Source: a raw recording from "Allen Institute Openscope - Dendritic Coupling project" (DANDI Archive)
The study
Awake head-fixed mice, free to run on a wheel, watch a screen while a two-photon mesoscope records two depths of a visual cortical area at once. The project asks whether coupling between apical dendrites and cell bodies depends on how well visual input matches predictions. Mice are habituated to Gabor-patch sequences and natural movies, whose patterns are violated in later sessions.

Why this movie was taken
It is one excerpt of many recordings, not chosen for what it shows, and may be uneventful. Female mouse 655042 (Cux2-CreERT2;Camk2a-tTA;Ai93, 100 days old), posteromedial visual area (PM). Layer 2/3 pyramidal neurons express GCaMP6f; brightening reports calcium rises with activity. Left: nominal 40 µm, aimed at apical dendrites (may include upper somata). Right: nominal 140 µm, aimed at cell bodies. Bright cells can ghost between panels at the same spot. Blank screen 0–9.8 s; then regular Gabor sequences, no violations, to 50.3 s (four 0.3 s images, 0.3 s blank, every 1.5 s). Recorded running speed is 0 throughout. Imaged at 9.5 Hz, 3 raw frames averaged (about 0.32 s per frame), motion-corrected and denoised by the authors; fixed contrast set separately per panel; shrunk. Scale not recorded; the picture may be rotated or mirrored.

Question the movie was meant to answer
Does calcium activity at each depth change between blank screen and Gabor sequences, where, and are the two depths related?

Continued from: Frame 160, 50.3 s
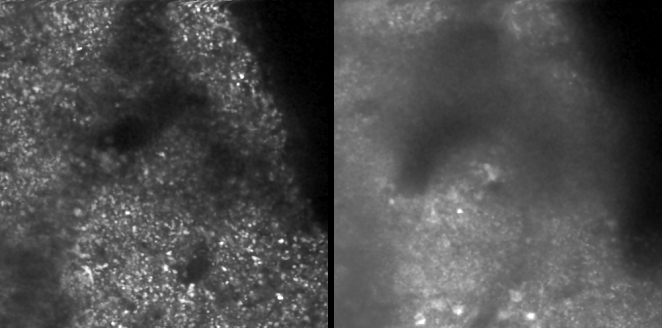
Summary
Layer 2/3 pyramidal neurons in PM receive long-range and feedback input on tufts in layer 1, and their deeper cell bodies combine it with local input to generate spikes. Spikes and dendritic regenerative events admit calcium, which GCaMP6f reports. Most of the field stayed quiet, but one patch of shallow processes, probably dendrites, beside the signal-free margin was active again and again. Groups of its puncta brightened together for about 0.3–1 s at roughly 3.5 and 6.5 s under the blank screen (0–9.8 s), and at 24, 28, 43 and 46.5 s during the Gabor sequences. The strongest event, at 24.3 s, raised about 22 of 50 puncta by more than 10% and one by about 40%, and reached a neighbouring group. Shared, partly changing membership suggests branches of one or a few tufts carrying back-propagated bursts or dendritic spikes. The deeper plane rose smoothly by about 1–4% in the same place each time, while no ring-like deep profile, a likely soma, showed a transient. The deep neuropil also wavered slowly by a few percent, usually more than the vessel shadow; summed activity, blood volume and focus drift are all possible causes. Some shallow puncta slowly brightened and others faded, probably by drifting through focus.

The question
The movie answers this partly. Between blank screen and sequences, neither depth shows a clear change: there is no step at 9.8 s, no plateau, and no rhythm at the 1.5 s cycle stronger than at neighbouring periods. The events lie in one place, occur in both conditions (two in 9.8 s, four in 40.5 s) and fall at different phases, so they are probably spontaneous. This argues against strong, widespread recruitment, but not against weak or sparse responses, especially beneath the vessel shadow. The two depths are related at that patch: their fast signals rise and fall together, with a correlation of about 0.9 and no lag longer than a frame. This is not yet tuft–soma coupling. The deep rise is blurred and has no resolved soma, so it may come from deeper processes of the active cells or from light produced by the shallow event. It does not copy the fine pattern of puncta, so a sharp ghost alone does not explain it.

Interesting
1. The recurrent shallow patch could be the tuft of one cell or several neighbouring tufts. One punctum stayed bright at 47.1 s after its neighbours had nearly recovered, which hints at separate branches or cells. Confidence is high that the events occurred and moderate that they are dendritic. Sparse labelling and tracing these branches to their somata would decide, and would test whether the deep glow is coupling.

2. Two bright spots occupy the same place at both depths. They are too bright in the deep plane to be ghosts of the shallow spots, since other equally bright shallow puncta leave only a faint deep trace. Processes running vertically, or ghosts of a very bright deep source, remain possible, and the display is clipped there. Much of the deep plane's fine texture also repeats the shallow pattern with a small constant offset, so some ghosting is likely. Imaging each plane alone, then taking a fine z-stack, would separate these.

3. Some deep profiles look ring-like, while at least one looks evenly filled. The filled cell may have GCaMP6f in its nucleus, which elsewhere accompanies altered calcium handling, or may simply be cut off-centre. The irregular deep cluster varies by only a few percent in 50 s, mostly with its surroundings, so it has strong expression, raised resting calcium or a poor indicator response. The brightest compact spots exceed the display range and cannot be judged. Running, stronger visual stimuli or simultaneous electrical recording could test responsiveness.

